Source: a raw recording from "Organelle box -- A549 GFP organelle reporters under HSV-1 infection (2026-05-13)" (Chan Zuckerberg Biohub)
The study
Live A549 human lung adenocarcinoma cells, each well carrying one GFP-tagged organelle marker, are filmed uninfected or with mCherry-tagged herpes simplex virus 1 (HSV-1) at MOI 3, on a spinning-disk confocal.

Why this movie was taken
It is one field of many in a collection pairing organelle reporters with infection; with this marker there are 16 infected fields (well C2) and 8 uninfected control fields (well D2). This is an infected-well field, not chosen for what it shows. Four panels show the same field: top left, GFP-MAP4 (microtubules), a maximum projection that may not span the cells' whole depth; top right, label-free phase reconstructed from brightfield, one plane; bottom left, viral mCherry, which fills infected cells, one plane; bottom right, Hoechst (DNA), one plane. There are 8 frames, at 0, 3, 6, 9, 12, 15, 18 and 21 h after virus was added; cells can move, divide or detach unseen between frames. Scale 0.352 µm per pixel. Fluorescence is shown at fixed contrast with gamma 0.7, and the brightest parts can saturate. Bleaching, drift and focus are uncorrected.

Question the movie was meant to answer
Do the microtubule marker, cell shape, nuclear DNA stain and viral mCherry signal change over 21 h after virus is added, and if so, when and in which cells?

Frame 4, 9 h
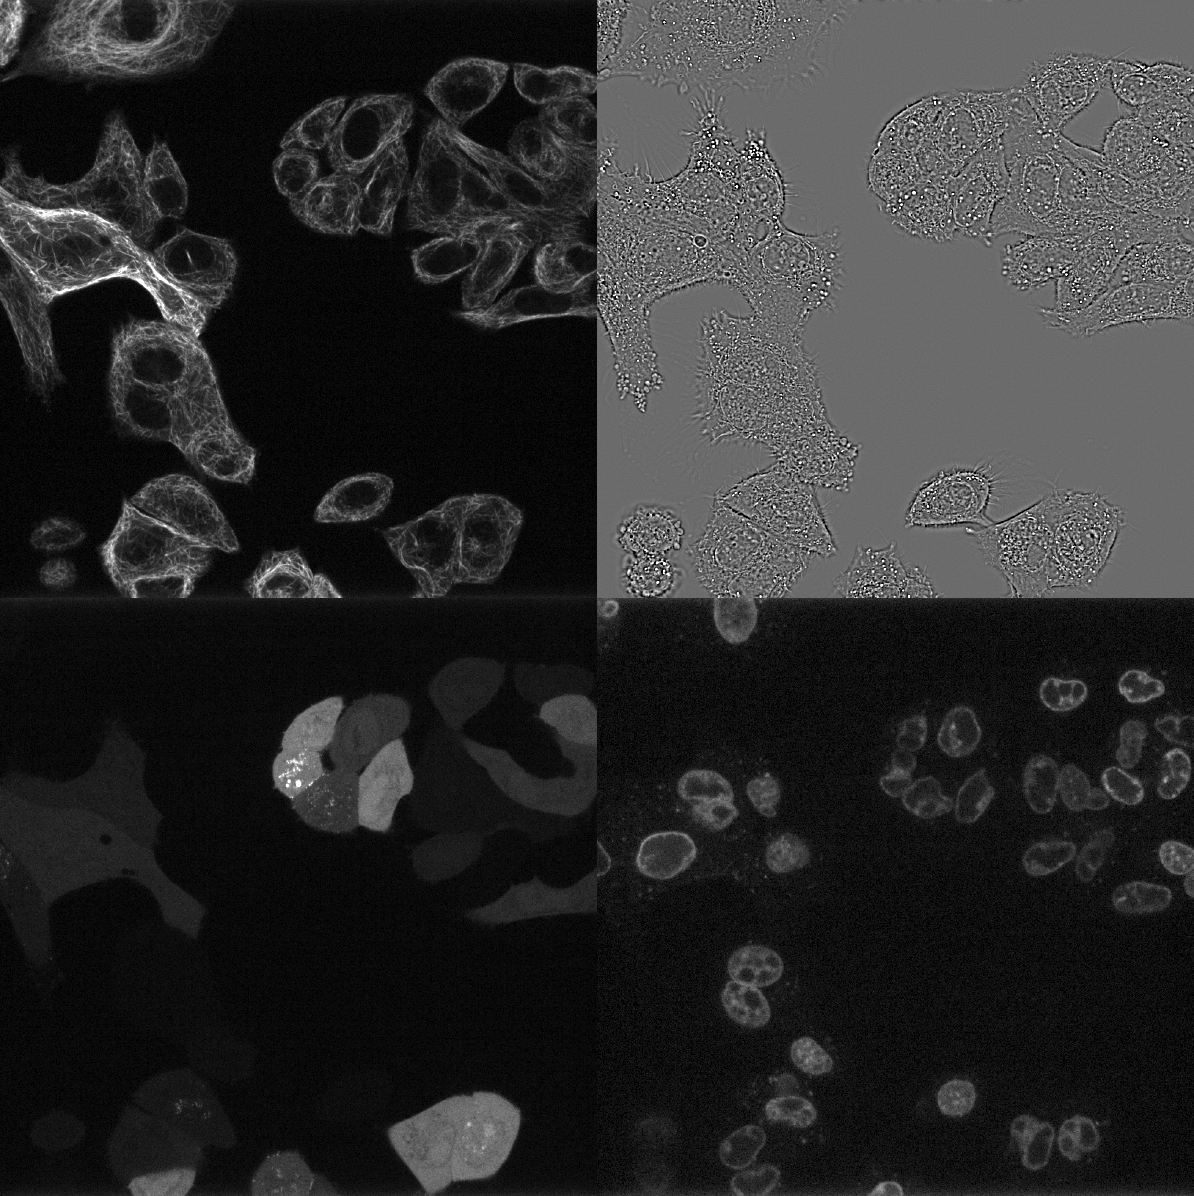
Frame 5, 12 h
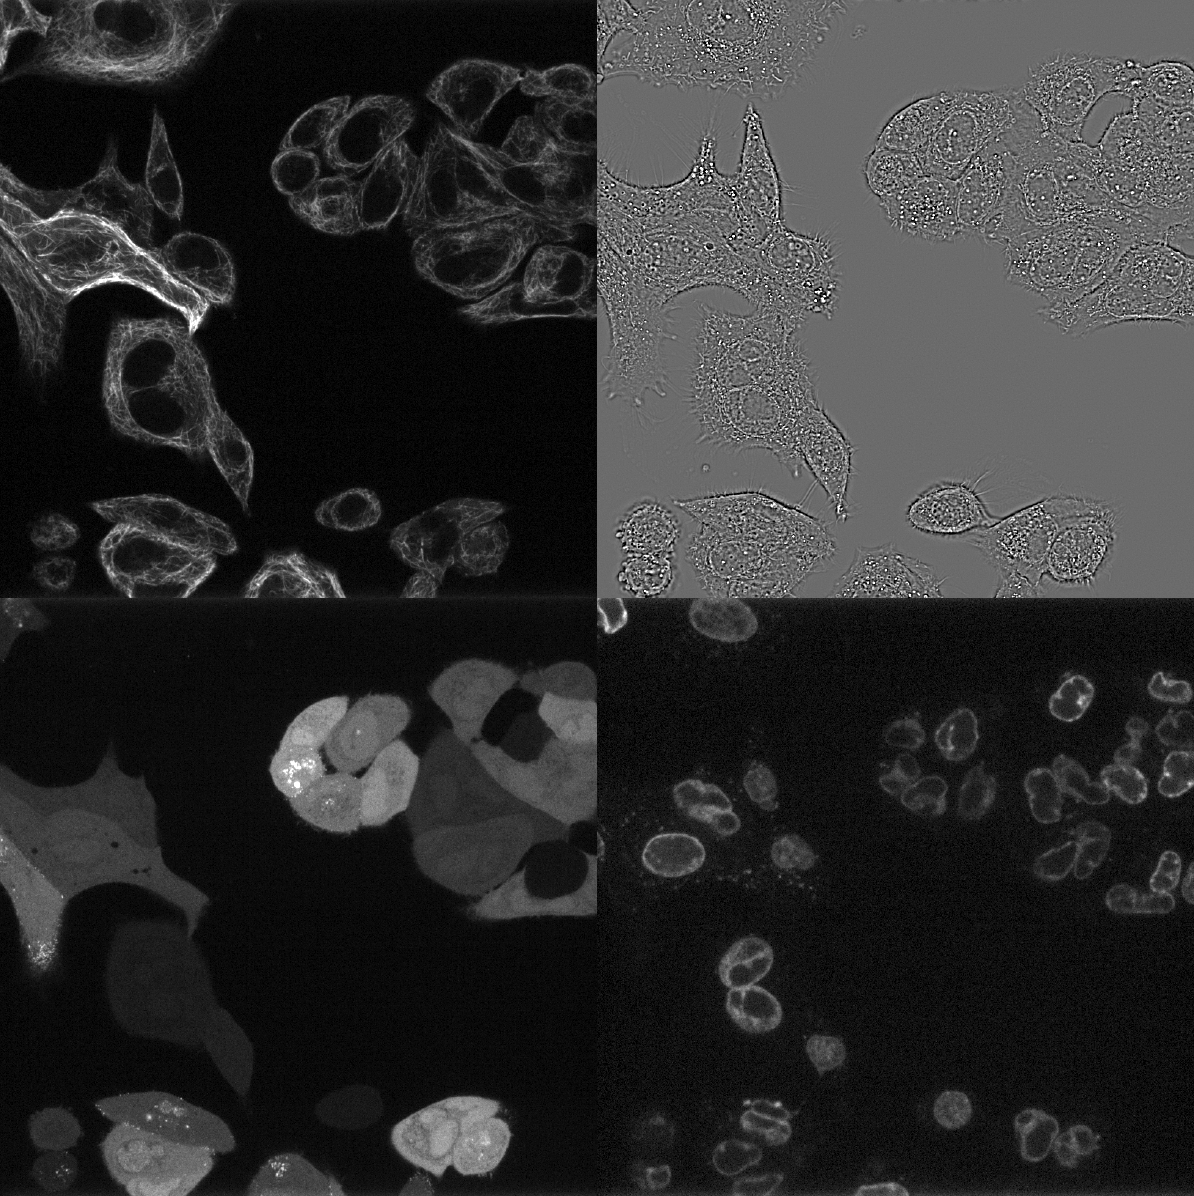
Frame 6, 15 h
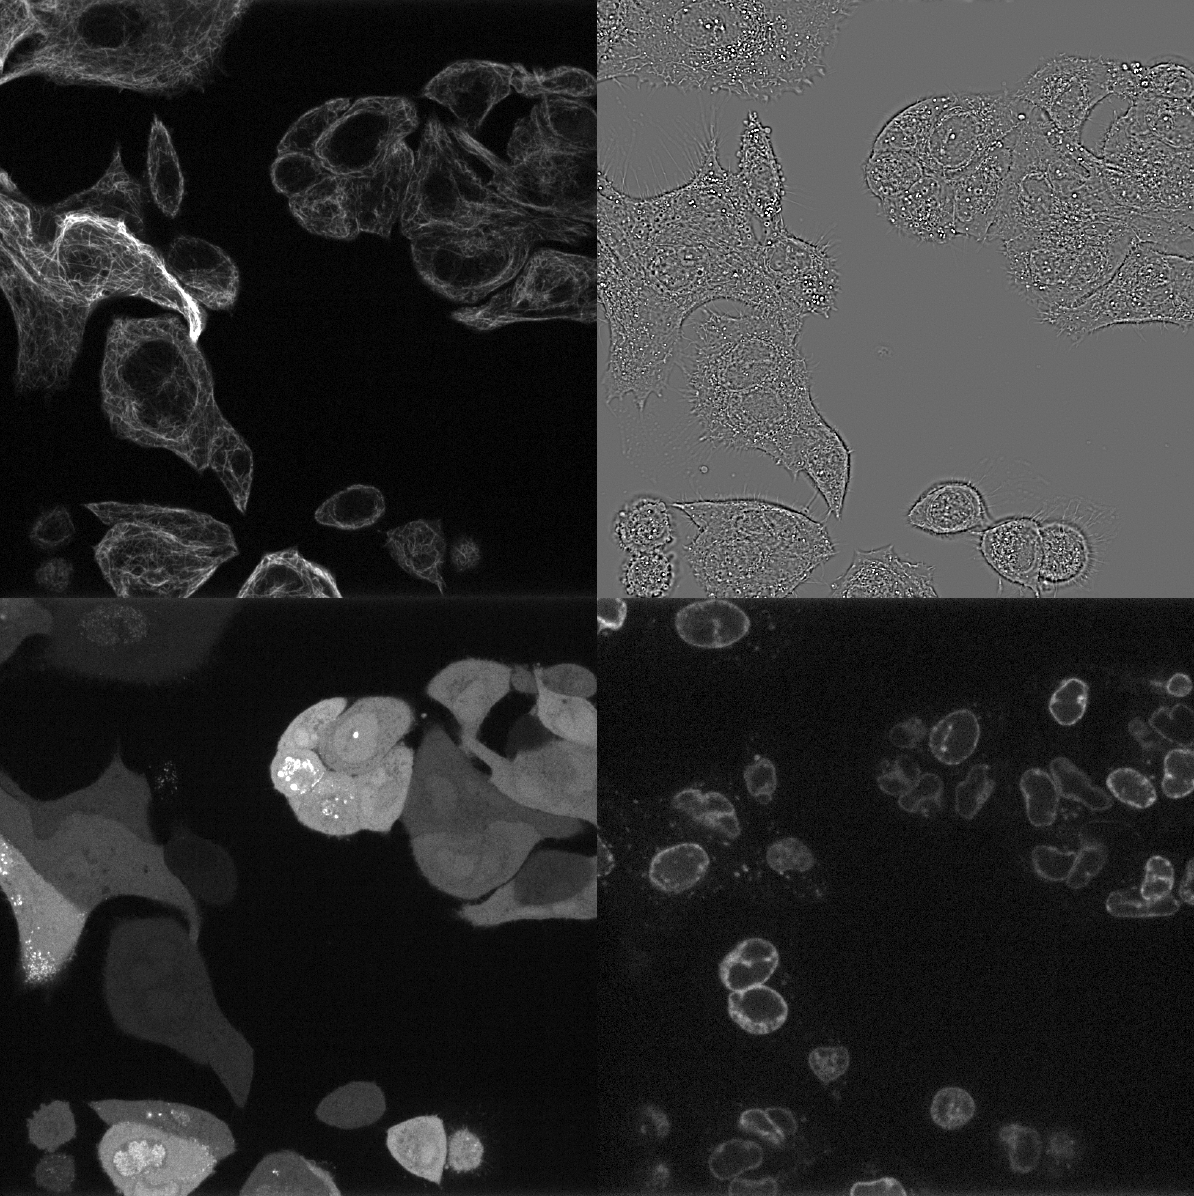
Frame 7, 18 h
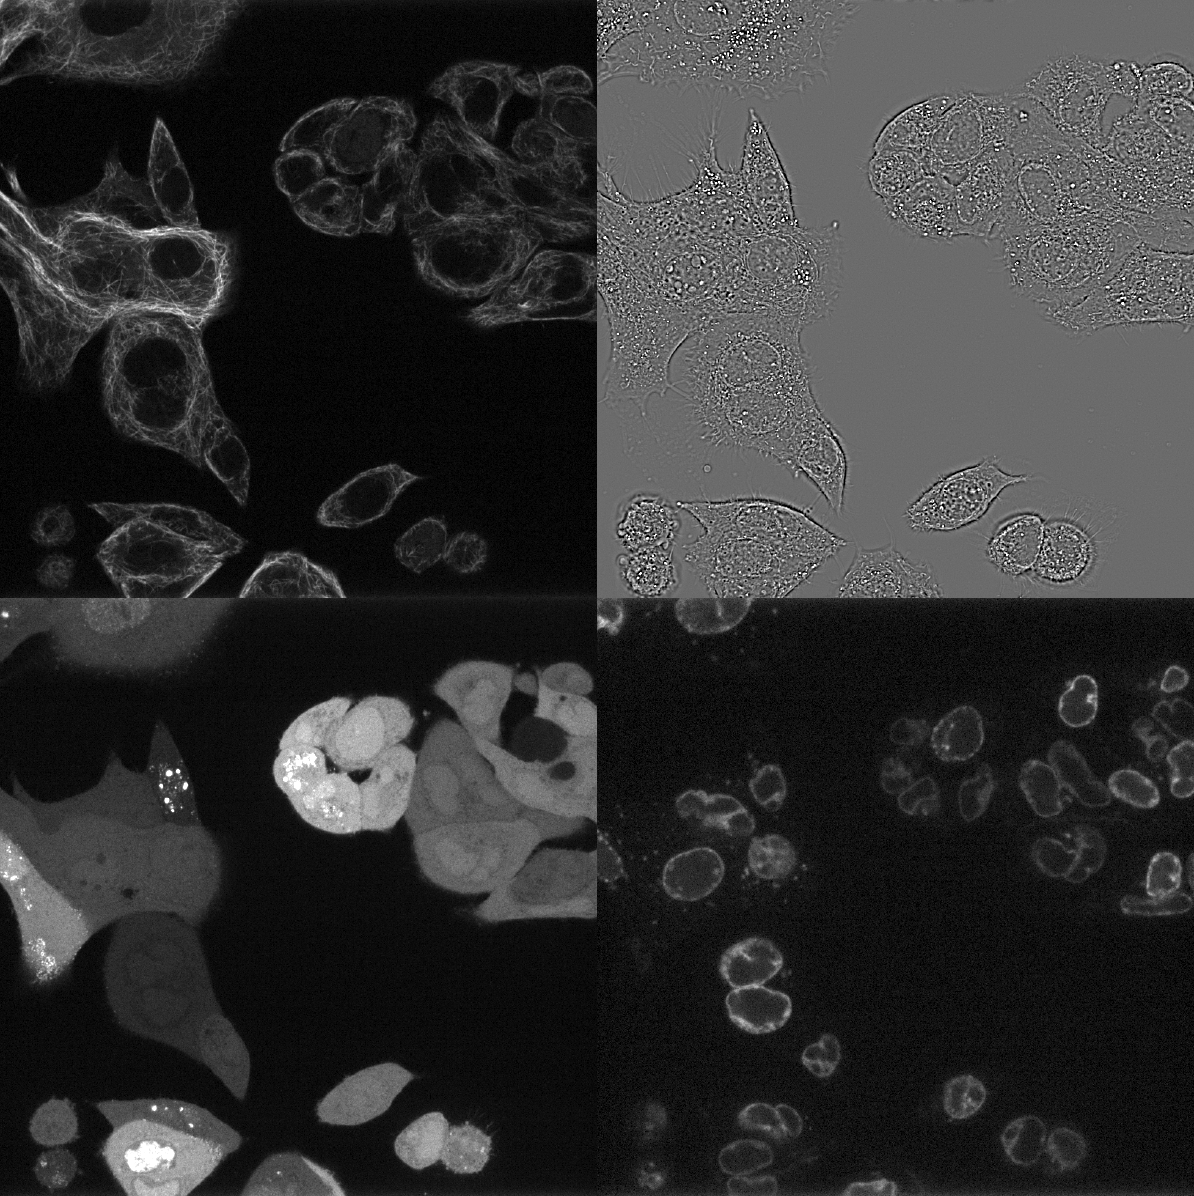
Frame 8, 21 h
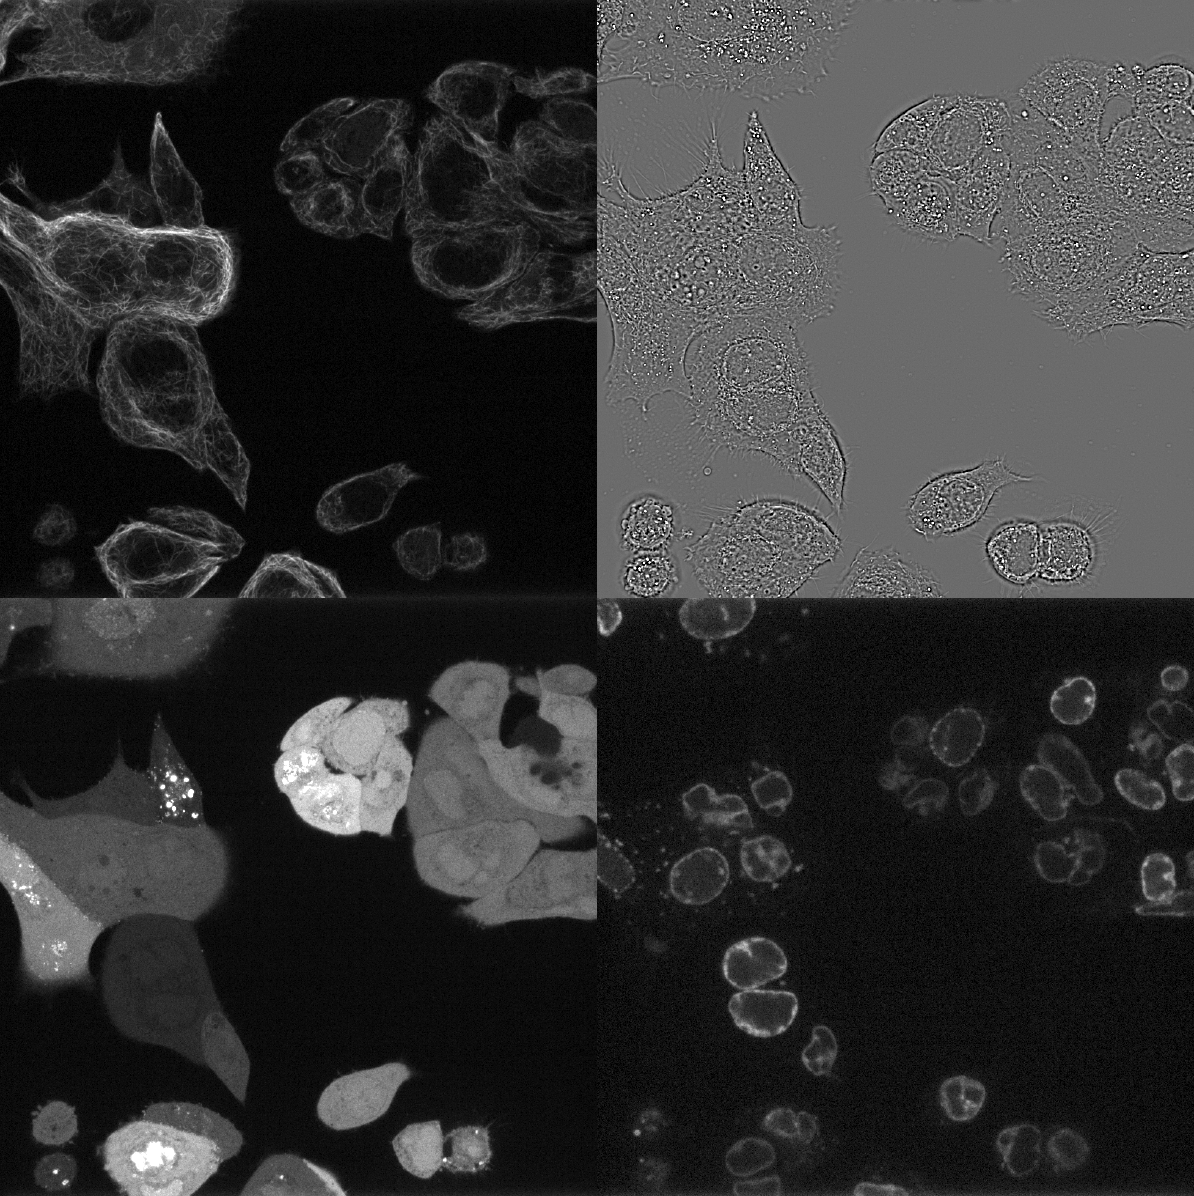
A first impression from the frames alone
Nucleus hollows and mCherry puncta form before any diffuse reporter. Seen: at 12 h the cell is mCherry-dark with an evenly stained nucleus. At 15 h it has only fine puncta over a nucleus already reduced to a Hoechst rim. At 18-21 h it has weak diffuse mCherry and larger, very bright, more numerous bodies. A reporter that fills other cells is concentrated in bodies here while the diffuse pool is low. Inference: the cell may capture the reporter at viral or aggregate sites as fast as it is made, or carry a virus variant with a poorly soluble or fused reporter, or the puncta may be a different object such as acquired debris. Hollowing is an indirect sign of replication compartments.

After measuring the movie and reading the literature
Viral reporter appears first as nuclear specks
In one herpes-infected cell, and one similar cell in a second field, the red viral marker is first caught as tiny specks at a nucleus whose DNA is being pushed aside, with almost no evenly spread red, whereas most cells show spread-out red by the time any specks are seen.

What cannot be tested comes first: the reporter's identity, the nature of the specks and their depth are unknown, so any mechanism is inference. The order 'hollow, then specks' is also unresolved, because both appear in one 3 h gap.

As HSV-1 replicates, host DNA is pushed to the nuclear edge, leaving a Hoechst rim. In this spindle-shaped cell the nucleus is filled and mCherry-dark at 12 h (core/rim 1.35). At 15 h it is hollow (0.70) with 8-9 faint specks; 8 of the cell's 10 specks lie in the nucleus, which is 38% of its area (p=0.009). Diffuse reporter is undetected in cytoplasm (15.0 against 13.4, patch SD 1.2), but the spot-free nucleus is slightly above dark (+4.9; largest dark disc +2.2). So 'before any diffuse' should read 'with almost no diffuse'. At 18-21 h the bodies are fewer, large and saturated, and the cell fills weakly. Nuclear enrichment of spot centroids is no longer significant (7/15, 10/28). The probable sister at 15 h has diffuse mCherry (+21), no specks and an unhollowed nucleus; their division was not watched.

How general is it? Of 77 automatically listed dim onsets in four infected fields, 10 had nuclear foci by eye, and 9 of those 10 already had diffuse signal (+12 to +44). One more cell, in a second field, matches the focal cell (+4.9, partly hollow). The claim holds for 2 of 11 foci-at-onset cells, in one well. Uninfected frames have no interior specks (0 in 16).

The likeliest account (about 0.5) is a reporter concentrating at late nuclear viral or aggregate sites, with these cells caught early on a continuum. Tagged VP26 gives such nuclei (PMC3432071; PMC4664988), amid chromatin marginalisation and asynchronous late expression. Against it: the record describes a filling reporter; many hollow cells fill without specks; and speckled and unspeckled nuclei are equally bright. Aggregating free mCherry (about 0.27), a mixed stock and debris (about 0.1 each) remain open.

Projection cannot have made the overlap, since mCherry and Hoechst are single planes, but one plane cannot exclude material above or below, and 3 h gaps can hide the true order.

The paper-level novelty is small: nuclear foci of tagged virus proteins are known; what remains is a rare within-cell order in two cells. Faster z-stacks with VP5 staining and the reporter sequence would decide.

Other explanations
1. Unfused mCherry aggregating in stressed infected cells (about 0.27). For: the stated filling reporter; rounded bodies, some cytoplasmic. Against: specks at the lowest expression, first within the nucleus.
2. Mixed virus stock or recombinant reporter (about 0.1). For: neighbours differ in mode at similar brightness (automated, 28-42% of mCherry-positive nuclei with 3 or more spots at 15-21 h). Against: no genetic data; asynchrony or cell state would look the same.
3. Lysosomal, acquired debris or overlying material (about 0.1). For: single plane; specks outside the nucleus at 18-21 h; in other2 the second cell's later bodies lie largely along and outside the nucleus at 12 h. Against: 8 of 10 specks nuclear at 15 h in an isolated cell.
4. Bleed-through, hot pixels, display (below 0.03). Against: 0 interior spots in 16 control frames, growth over three frames.

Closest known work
Nearest, PMC3432071 (opened): tagged-VP26 HSV-1; nuclei classed none/single/grainy/aggregated; with one GFP tag 25% of nuclei aggregated at 6 h, 70% at 10 h; chromatin marginalised. Same: foci in a subset of nuclei inside marginalised chromatin. Differs: known fusion, fixed time points. Left as new: only the within-cell live order, specks with almost no diffuse reporter, in 2 cells, with an unidentified reporter.
PMC4664988 (opened): review; FP-VP26 assemblons are dead-end aggregates depending on dimerisation and expression; recombination can alter reporters.
PMC6832731 (opened): live Hoechst marginalisation concurrent with replication compartment growth; no such reporter order in the passages read.
PMC10901367 (opened): mCherry-VP26 late reporter, heterogeneous single-cell timing.
PMC7948757 (opened): eYFP-VP26/gM-mCherry live imaging at MOI 3; staging only.
de Oliveira et al. 2008, live HSV-1 compartment dynamics: seen only as a citation, not found or opened; by title it could contain this order.

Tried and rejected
Background boxes overlapping the bright colony discarded, redone locally.
Automated candidates other3 (295,54) and other4 (271,304) were diffuse cells, rejected by eye. Cell other2 (457,229) at 15 h has a few specks outside the nucleus and no diffuse signal, then a grainy nucleus with diffuse signal at 18 h: onset missed, not counted.
The automated '31 of 88 onsets with 3 or more spots' contains segmentation and tracking errors; replaced by the reviewed count. Merged masks in other2 at 9 h replaced by hand-placed discs. Control spots in a check lie at the image border.
The GFP maximum projection is not used for the specks; mCherry and Hoechst are single planes, so projection cannot create the overlap, but a single plane cannot exclude material just above or below, nor diffuse signal out of plane. Three-hour sampling can hide order. Gamma was inverted; saturation prevents sizing bodies at 18-21 h. The movie frames are reduced in size, which can merge or lose fine specks.

